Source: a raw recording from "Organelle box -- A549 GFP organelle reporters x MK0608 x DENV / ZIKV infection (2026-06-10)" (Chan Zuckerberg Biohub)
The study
Live human lung adenocarcinoma A549 cells, each well carrying one GFP organelle marker and one mCherry virus reporter, are imaged with or without dengue or Zika virus, and with MK-0608 (an inhibitor of viral genome replication) or its solvent DMSO.

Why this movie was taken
It is one of 16 fields of the Zika virus plus 30 µM MK-0608 condition with this marker; the collection also has Zika plus DMSO, uninfected plus DMSO and uninfected plus MK-0608. It was not chosen for what it shows. Top left: GFP-SEC61B, endoplasmic reticulum (maximum projection, perhaps not the whole cell depth). Top right: label-free phase, one plane. Bottom left: mCherry pAL17, a Zika translocation sensor; from general knowledge, such sensors are anchored in the ER and move into the nucleus once cut by the viral protease. Bottom right: merge, GFP green, mCherry magenta. Spinning-disk confocal, 0.352 µm per pixel, gamma 0.7, fixed contrast; bright parts can saturate. Four frames, 0, 6, 12 and 18 h after the first; filming began a few hours after virus was added, dose not given. Cells can move, divide or detach unseen between frames. No correction for bleaching, drift or focus.

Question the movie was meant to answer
In virus-exposed, drug-treated cells, do the sensor's location, the ER marker or the cells' appearance change over 18 h, and in which cells?

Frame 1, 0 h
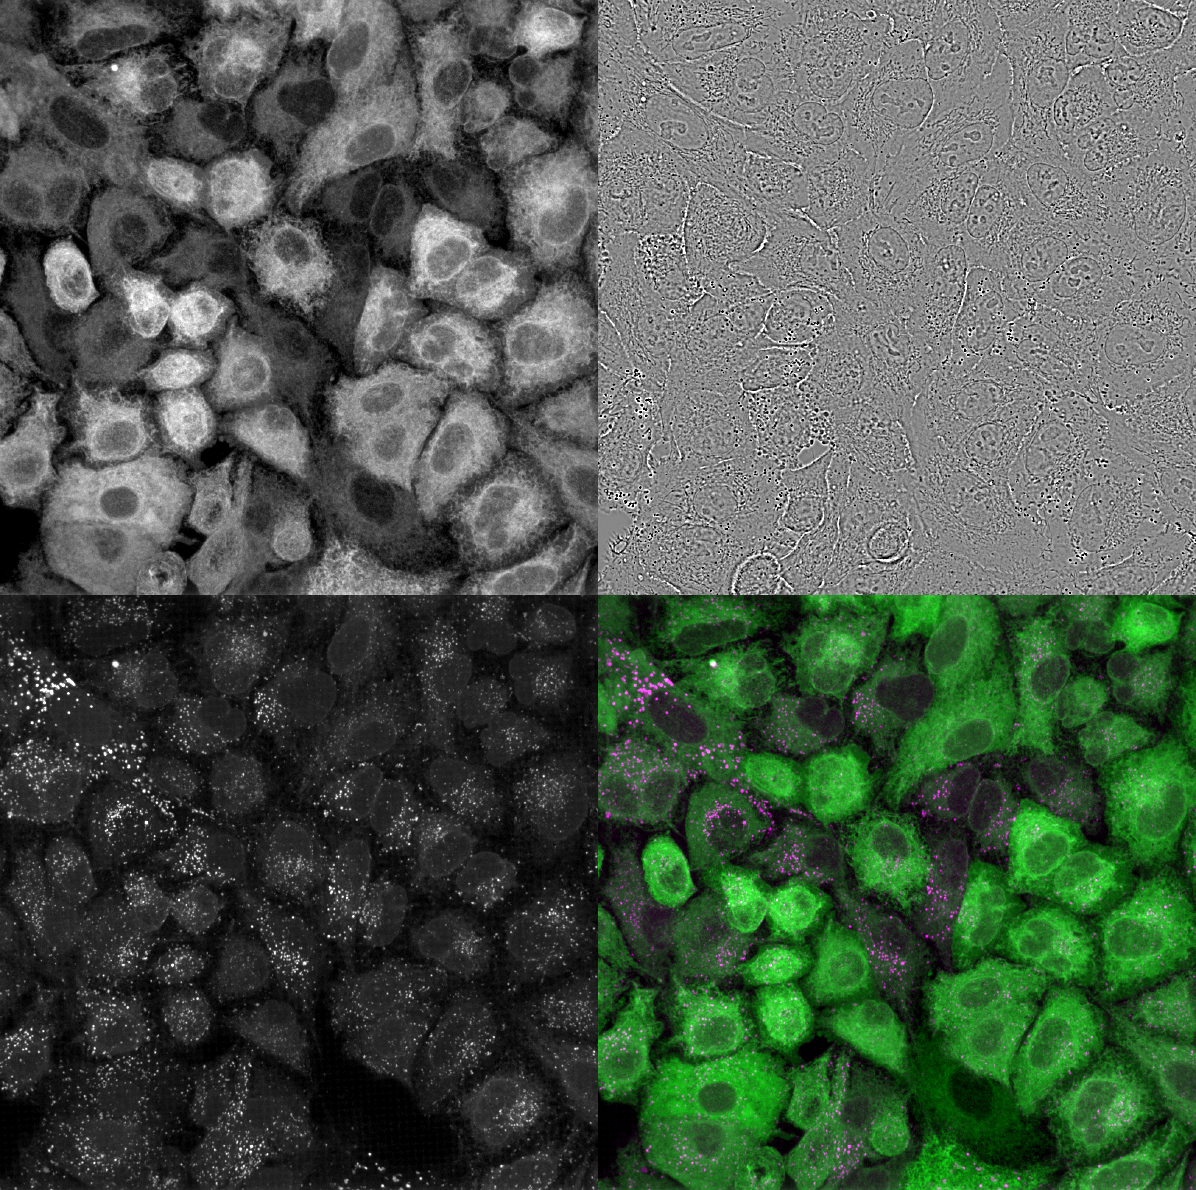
These A549 lung cells carry the organelle on which Zika virus would build its replication sites. SEC61B, part of the translocon that threads new proteins into the ER, marks the nuclear envelope and ER network. Zika's genome is translated at this membrane into a polyprotein, which the viral NS2B-NS3 protease helps cut. The same protease should free the sensor's mCherry from its ER anchor and let it enter the nucleus. MK-0608, a nucleoside analogue, blocks the viral polymerase, so incoming RNA can still be translated but should not be amplified. The experiment asks whether that keeps protease below what the sensor can detect.

A few hours after exposure, the cells form a nearly confluent, mostly well-spread layer, with nucleoli visible in phase. Their ER looks ordinary, with nuclear rims and lacy edges and no obvious dense perinuclear mass like those flaviviruses can induce. SEC61B level varies greatly between neighbours, probably reflecting expression.

The sensor looks intact. Its brightest mCherry sits in cytoplasmic puncta, often beside the nucleus, which may be lysosomes holding degradation-resistant mCherry, or aggregates. Away from the puncta, a dimmer mCherry signal traces the same nuclear rims and lacework as SEC61B, as expected of uncut sensor held in the ER. No nucleus stands out; the faint nuclear haze is baseline, since uninfected cells have it too. Which cells took up virus cannot be told yet.

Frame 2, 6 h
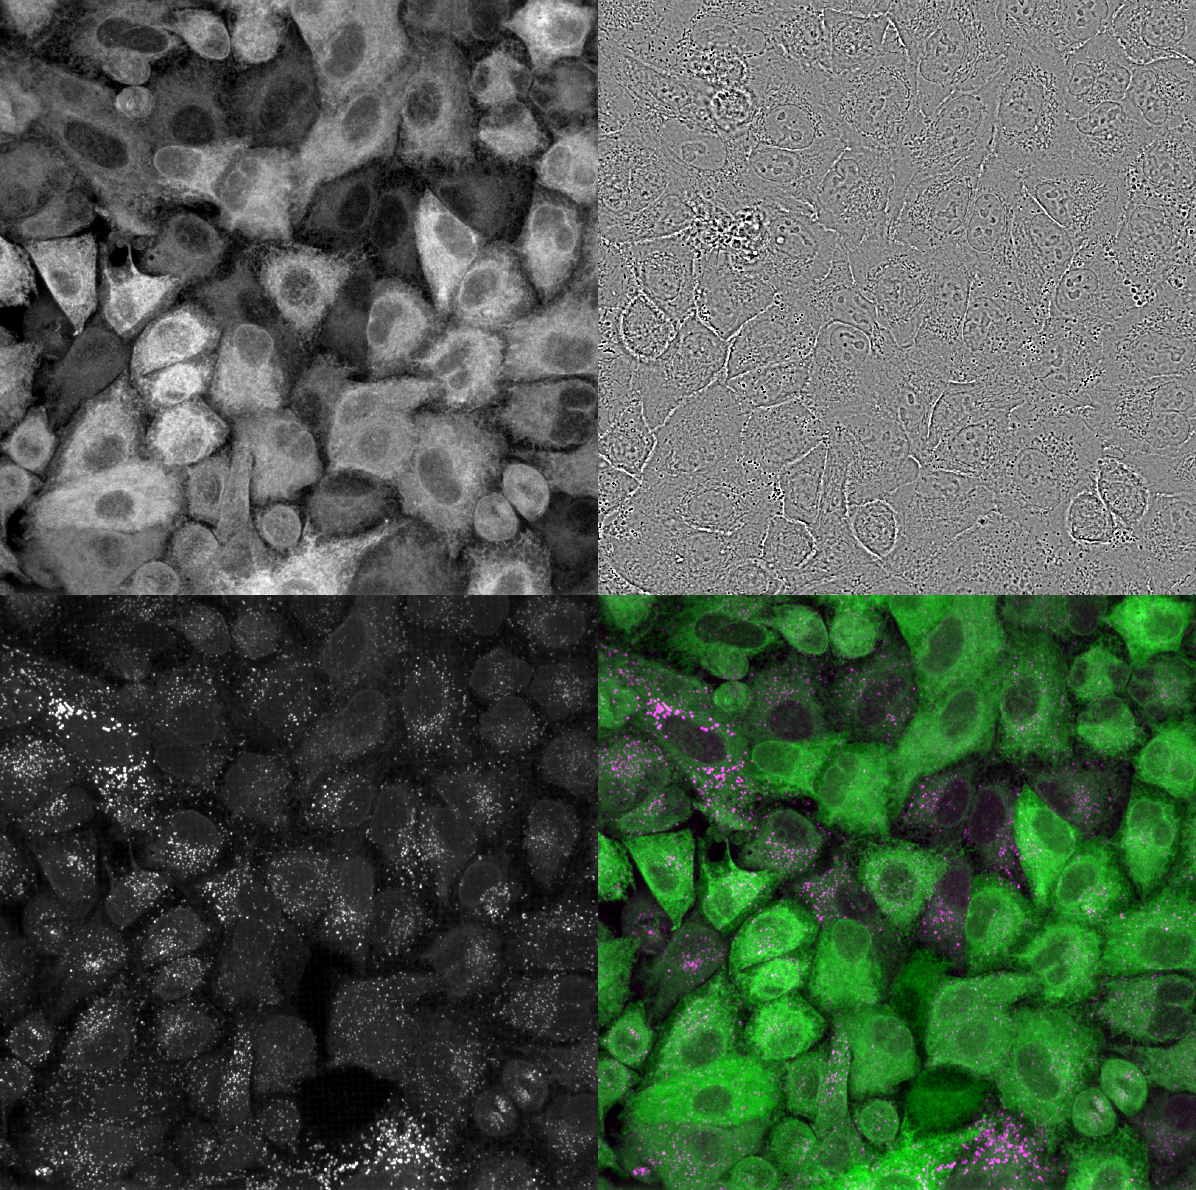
The monolayer keeps moving and dividing, with no visible sign of viral protease activity. Even where the sensor's puncta are bright, no nucleus has clearly gained mCherry, and its dimmer signal still follows the ER. SEC61B outlines nuclear rims and lacy peripheral ER, without an obvious new dense perinuclear mass. In an infected well given only solvent, some nuclei had already filled by this time, so MK-0608 may be holding the protease back; with one well of each, too few infected cells or a later start remain possible.

Two pairs look like recent daughters. One lies near the lower right: small, rounded neighbours. The other, in the upper left, is caught late in division: two rounded SEC61B-positive cells, with mCherry gathered where they meet, sit above the layer and so look coarse in phase. They lie where a cell with a lobed nucleus was at 0 h, probably their mother.

At 0 h one large SEC61B-positive cell nearly lacked mCherry; now two such cells lie nearby, possibly its progeny. Cells without sensor cannot report infection, and their darkness shows that the faint haze elsewhere is real mCherry.

A second granular cluster in the upper left holds faint SEC61B-rimmed blebs at the edge of a small gap, probably the remains of a dying cell. Its cause is unknown; it alone does not indicate viral killing.

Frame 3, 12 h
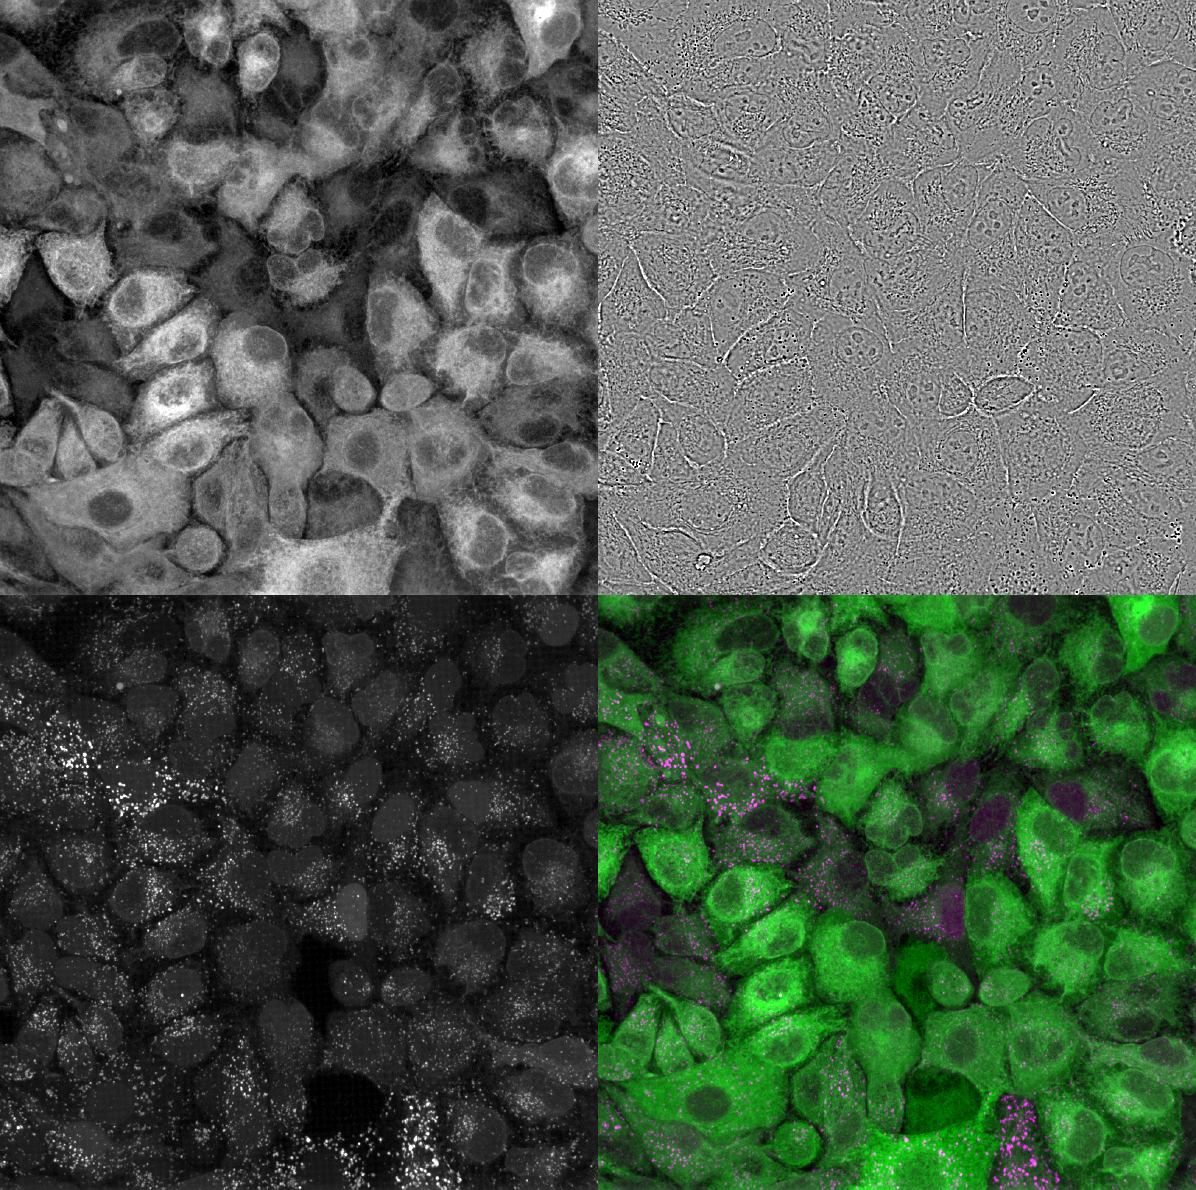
The sensor's mCherry now fills at least one nucleus clearly, the first change in this field that fits viral protease activity. The cell is weakly SEC61B-positive, near mid-field and beside a sensor-free one: its nucleus is a smooth disc about 1.7 times as bright as at 6 h and about three times its cytoplasm. A few other nuclei look like fainter discs, but such discs are about as common in uninfected cells, so they are not evidence of cutting. Over the field as a whole, the dim mCherry still largely follows the ER. The sensor-free cells stay dark, so a general background rise is unlikely, although non-viral release of mCherry could contribute.

SEC61B has also gathered beside the nucleus in several cells, most brightly in a few near the top of the field. Flaviviruses are known to concentrate ER this way [PMC10754076]. An off-centre nucleus with mildly brighter ER beside it also occurs in crowded uninfected cells, so only the densest masses are suggestive. If both signs are viral, MK-0608 has probably not blocked replication completely.

Cells still divide: the upper-left pair from 6 h has flattened into two adjoining cells, and two cells with lobed nuclei lie where one triangular cell sat, probably its daughters. The nearby remains have cleared and the gap has closed, with no widespread cell loss.

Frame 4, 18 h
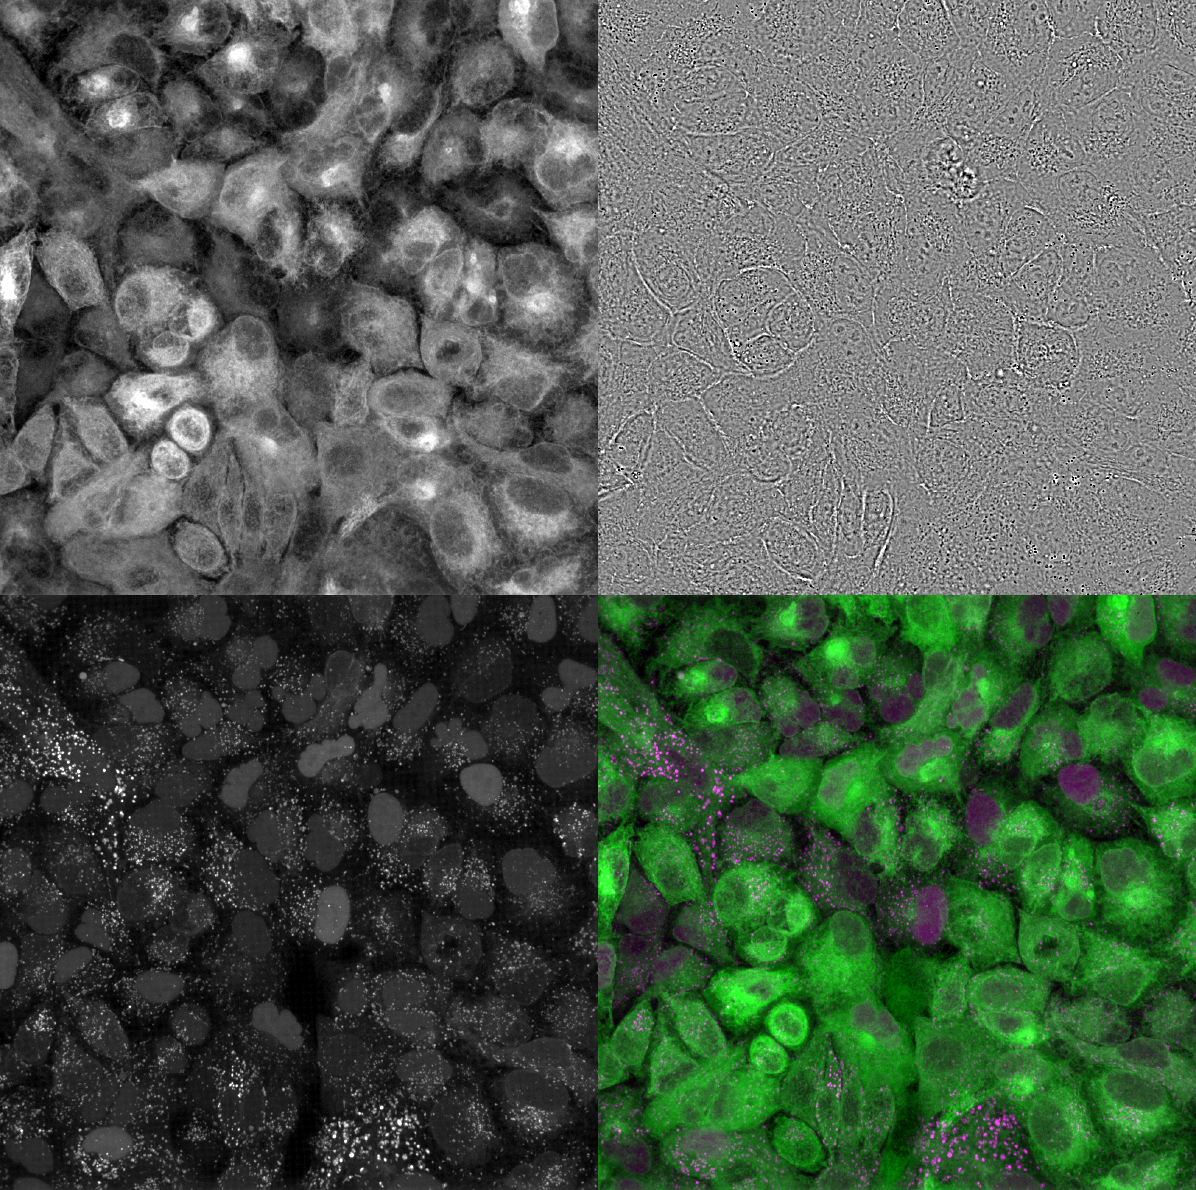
Protease activity now looks widespread: mCherry fills many more nuclei, to differing degrees. About 25 of 57 measurable nuclei hold at least twice the mCherry of nearby cytoplasm, against 1 of 41 and 3 of 49 in uninfected fields at this time. The mid-field cell's nucleus is about 1.4 times as bright as at 12 h, and several cells above it have joined it. As nuclei fill, the dim mCherry elsewhere largely stops following the ER, as expected when the sensor is cut from its anchor. Sensor-free cells stay dark, so this is not a general background rise.

The ER has also condensed into compact, bright SEC61B masses beside many nuclei. In several cells, including one above mid-field and one below, such a mass lies against an indented, mCherry-filled nucleus. Uninfected cells, similarly crowded, lack these masses, which favours viral remodelling: Zika replication vesicles are known to cluster with ER on one side of the nucleus in A549 cells [PMC13288479]. Both upper-left daughters of the division at 6 h now show a mass and a filled nucleus.

Infection therefore probably progresses despite MK-0608, but late: in the solvent-treated infected well most measurable nuclei had filled by 12 h, and more brightly. With one well of each, unequal infection could contribute.

The monolayer remains largely intact. One new granular clump may be a dying cell or debris, and two small, rounded SEC61B-bright neighbours may be recent daughters.

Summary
Zika translates its genome at the ER, where its protease helps cut the viral polyprotein; the same protease should release the sensor's mCherry from the ER so that it enters the nucleus. MK-0608 should limit this by blocking genome amplification, though not translation of incoming RNA. At 0 and 6 h, mCherry was brightest in cytoplasmic puncta and otherwise followed the ER, no nucleus had clearly gained it, and SEC61B outlined ordinary nuclear rims and lacy ER. By 12 h, a weakly SEC61B-positive cell near mid-field had a nucleus filled with mCherry, and some ER had gathered beside nuclei. By 18 h, many nuclei contained mCherry to differing degrees, the remaining dim mCherry matched the ER much less, and compact SEC61B masses lay beside many nuclei, some of them indented. Uninfected wells showed neither change, so these probably report viral protease activity and ER remodelling. The monolayer kept rearranging and dividing, with a few probable deaths and no widespread loss.

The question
Largely answered for this field. The sensor relocates to the nucleus clearly in one cell by 12 h and in many by 18 h (about 25 of 57 measurable nuclei, against 1 of 41 and 3 of 49 in uninfected fields), most strongly in the mid-field cell and several above it. The ER marker condenses beside nuclei in several cells at 12 h and in many at 18 h, and several cells show both changes. Phase shows little beyond movement, division and scattered debris. Sensor-free cells stay dark, arguing against a general background rise, but cannot report infection. Protease activity despite MK-0608 is the likeliest reading, yet no independent infection marker confirms it. Compared with two fields of an infected, solvent-treated well, where some nuclei filled by 6 h and most measurable nuclei by 12 h, the change comes later and weaker, fitting delay rather than a complete block. A second field of the treated well also filled mainly by 18 h. One well per condition cannot exclude unequal infection.

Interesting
1. One cell was caught dividing in the upper left at 6 h, and by 18 h both daughters had filled nuclei and dense perinuclear ER. Either the mother was already infected and passed virus to both, or each was infected separately. Moderate confidence in the lineage, low in its cause, since frames are 6 h apart. Test: faster imaging with viral antigen staining.

2. Two cells packed with the largest puncta, upper left and bottom, lack comparably bright nuclei at 18 h. Their mCherry may be trapped in lysosomes or aggregates, or they may be uninfected. Puncta alone do not prevent release: in a solvent-treated infected field, a cell just as packed filled both its nuclei. The mismatch is fairly clear, the cause uncertain. Test: co-stain LAMP1 and viral antigen.

3. One rounded cell right of mid-field at 18 h has a dark ring excluding both SEC61B and mCherry around a brighter centre, probably a prometaphase chromosome ring. Division may continue late; its infection status is unknown. Moderate confidence. Test: a DNA dye, faster imaging and viral antigen staining.

